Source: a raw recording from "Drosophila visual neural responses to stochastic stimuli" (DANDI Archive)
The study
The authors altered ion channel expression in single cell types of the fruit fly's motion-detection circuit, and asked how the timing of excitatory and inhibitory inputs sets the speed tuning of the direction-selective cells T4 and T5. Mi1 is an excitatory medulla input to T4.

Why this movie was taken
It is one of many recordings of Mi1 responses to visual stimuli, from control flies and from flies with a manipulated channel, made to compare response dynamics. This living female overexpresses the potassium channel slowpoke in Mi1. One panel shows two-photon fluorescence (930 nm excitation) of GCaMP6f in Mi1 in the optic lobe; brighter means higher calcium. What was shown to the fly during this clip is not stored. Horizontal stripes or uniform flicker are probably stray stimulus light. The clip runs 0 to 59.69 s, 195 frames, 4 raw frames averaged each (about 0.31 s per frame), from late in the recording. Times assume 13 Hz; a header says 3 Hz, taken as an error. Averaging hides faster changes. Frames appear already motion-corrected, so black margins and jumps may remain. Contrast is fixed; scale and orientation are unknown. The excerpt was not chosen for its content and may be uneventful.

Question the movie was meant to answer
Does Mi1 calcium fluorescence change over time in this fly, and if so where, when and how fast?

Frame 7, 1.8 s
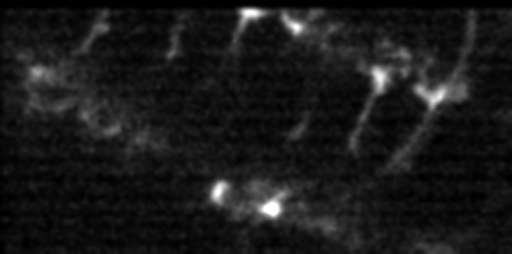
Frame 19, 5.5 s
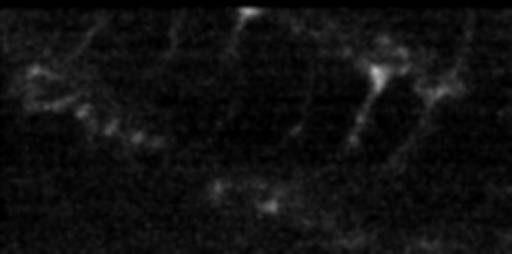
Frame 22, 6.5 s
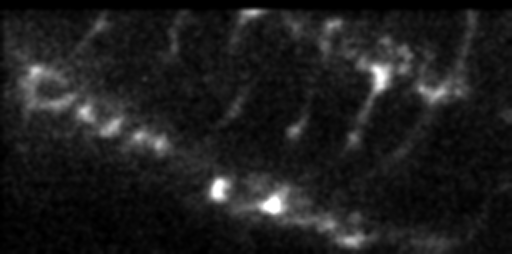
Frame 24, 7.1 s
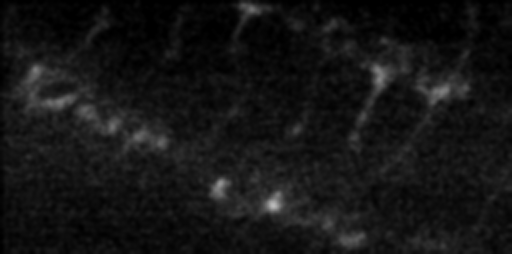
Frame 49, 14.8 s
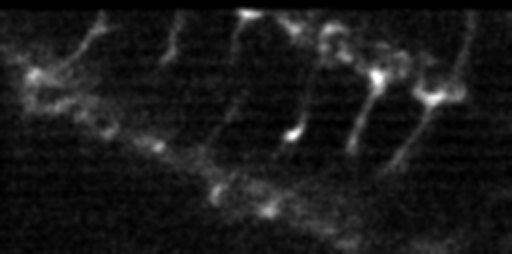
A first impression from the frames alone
Arbor shapes, not just brightness, switch with the stripe bouts, suggesting stimulus-locked movement of the optic lobe. Three distant structures change form together. In many stripe frames (1.8, 3.4, 14.8, 44.3, 52.6 s) the outer axon is broad and curved, the ring is flattened or one-sided, and the last lower-row swelling is weak. Between bouts (6.5, 7.1, 27.4, 56.9 s) the axon is usually thin and straight, the ring is open and the swelling is distinct. Calcium should change brightness but not the course of an axon. A small repeated shift in depth or tilt would explain this, perhaps from a behavioural reaction of the fly to the stimulus, such as body, head or eye-muscle movement (a guess). It could create part of the ten-second calcium rhythm, and the thin and broad outer axon could even be two neurites at different depths. The match is imperfect: the axon is still fairly broad at 56.0 s.

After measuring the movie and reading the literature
Arbors change relative brightness; no axon movement shown
In one fly, branches that seemed to change shape with each bout of probable stimulus light mainly became brighter or dimmer relative to each other, and although the whole stored picture slid slightly with the bouts, the black borders suggest that image alignment, not the brain, may have moved it.

The main test of the movement idea, a structural marker or an image volume, cannot be run on this file, and neither raw frames nor stored alignment offsets were available. Everything below concerns six bouts in one fly.

The reader saw the outer Mi1 axon, a ring-shaped arbor and the last lower-row swelling change form with bouts of stripes. The bouts are genuine. After I aligned the frames on compact structures, the axon's fitted width was larger during stripes in only three or four of six bouts, with intervals within about 0.6 display pixels. The ring was equally open on average. The fits detect added blur and shift. The reader's chosen frames do differ in width and course, but the whole series has no clean switch. A brighter axon crosses a fixed display level over a greater width, which probably made it look broad.

Two parts survive. The ring becomes more one-sided in 6/6 bouts, one of them barely, because its lower rim dims. The last swelling dims in 6/6 (5/6 relative to its neighbour). The outer axon and hub brighten in 5/6. These are seen changes in relative brightness. That calcium causes them is inferred: different neurites responding differently to a stimulus is ordinary for retinotopic Mi1 cells (established knowledge), and the hub's rise over three seconds differs from the swelling's quick fall, unlike one common depth change.

Averaging and alignment matter. The stored picture slides down during stripes in 6/6 bouts, by 1.47 px, although a circular-shift null reaches the consensus in 28%. The black margin grows similarly, so implied tissue movement averages -0.15 px, with an interval of -0.90 to 0.59. That suggests that alignment added the slide, but I could not reproduce such an error from the brightness change, and frame by frame the two measures agree only partly. Three other striped movies lack a clear vertical slide. Four raw frames are averaged per frame, which hides faster motion and blurs the margin.

Some evidence favours the reader. Several lower-row structures dim together; ring and swelling stay weakly coupled beyond the average cycle (r -0.20); and the swelling tile changes appearance more than others. A small depth shift therefore remains possible, at about 15 to 20%. Nearest opened paper: depth motion distorting small synaptic signals in mice (PMC7318612). Flies also move their retinas to visual motion (PMC10103069), which does not test this. The source paper was unreadable. I judge the movement interpretation unsupported, not disproved; fixed regions on these frames should be re-aligned first.

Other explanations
1. Stimulus-locked depth shift or tilt (the reader's idea), about 20%. For: swelling, spots, chain and lower rim dim together in 6/6 bouts; ring-swelling coupling r -0.20, about twice the null sd; the swelling tile resembles its template less in ON (0.87 vs 0.96) and moves less than the others (0.91 vs about 1.4 px). Against: no consistent axon width or ring-opening change; different time courses; ring-axon coupling has the opposite sign (-0.18) and swelling-axon is 0.10. Needs a structural marker; cannot be run.
2. Slide alone, read at fixed positions, about 10%. For: one-sidedness follows margin and frame position (r 0.45, 0.70). Against: one-sidedness and swelling loss remain after re-registration.
3. Real lateral movement of the tissue, about 10%. Implied raw movement has the slide's direction in 2/6 bouts, but its CI still allows about 0.9 px.
Within any of these, the broad axon look: a display threshold plus chosen frames is likely (about 75%), because fixed-level width changes and fitted width does not. Alternation of two strands is unlikely: their ratio is 0.55 ON, 0.58 OFF, with no period. Additive stray light cannot dim one rim while another process brightens.

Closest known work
Nearest: PMC7318612 (opened by passages). Same: depth motion makes false intensity changes in small structures. Different: mouse cortex, running, reference volume and structural marker. Nothing new is left beyond one unproved case in a fly.
PMC10103069 (opened by passages). Same: Drosophila move tissue under the eye (the retina) in response to visual motion. Different: passages read do not report medulla displacement in imaging.
PMC12214772 (opened by passages). Same: brain translation, rotation and deformation confound fluorescence. Different: freely moving larva, two-colour volumes.
PMC9142688 (not opened; abstract). Same: registration errors in two-photon data. Different: slow non-uniform distortion, mouse cortex.

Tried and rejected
Axon fits without re-registration: no width difference. A slightly irregular first bout mask was replaced. Black margins read directly as tissue movement: dropped once stored structures were found to move with them. Estimator bias from brightness as the source of the slide: rejected, at most 0.07 px. Brightness-driven registration error: not reproduced (0.1 px). Stripes as sufficient cause: not supported, vertical differences -0.17, -0.02, -0.01 px in other striped movies. The coarser tile grid gives 1.29 px here, reached by 30% of circular shifts. My earlier statement that lateral movement above half a pixel was excluded was too strong; the CI allows about 0.9 px.

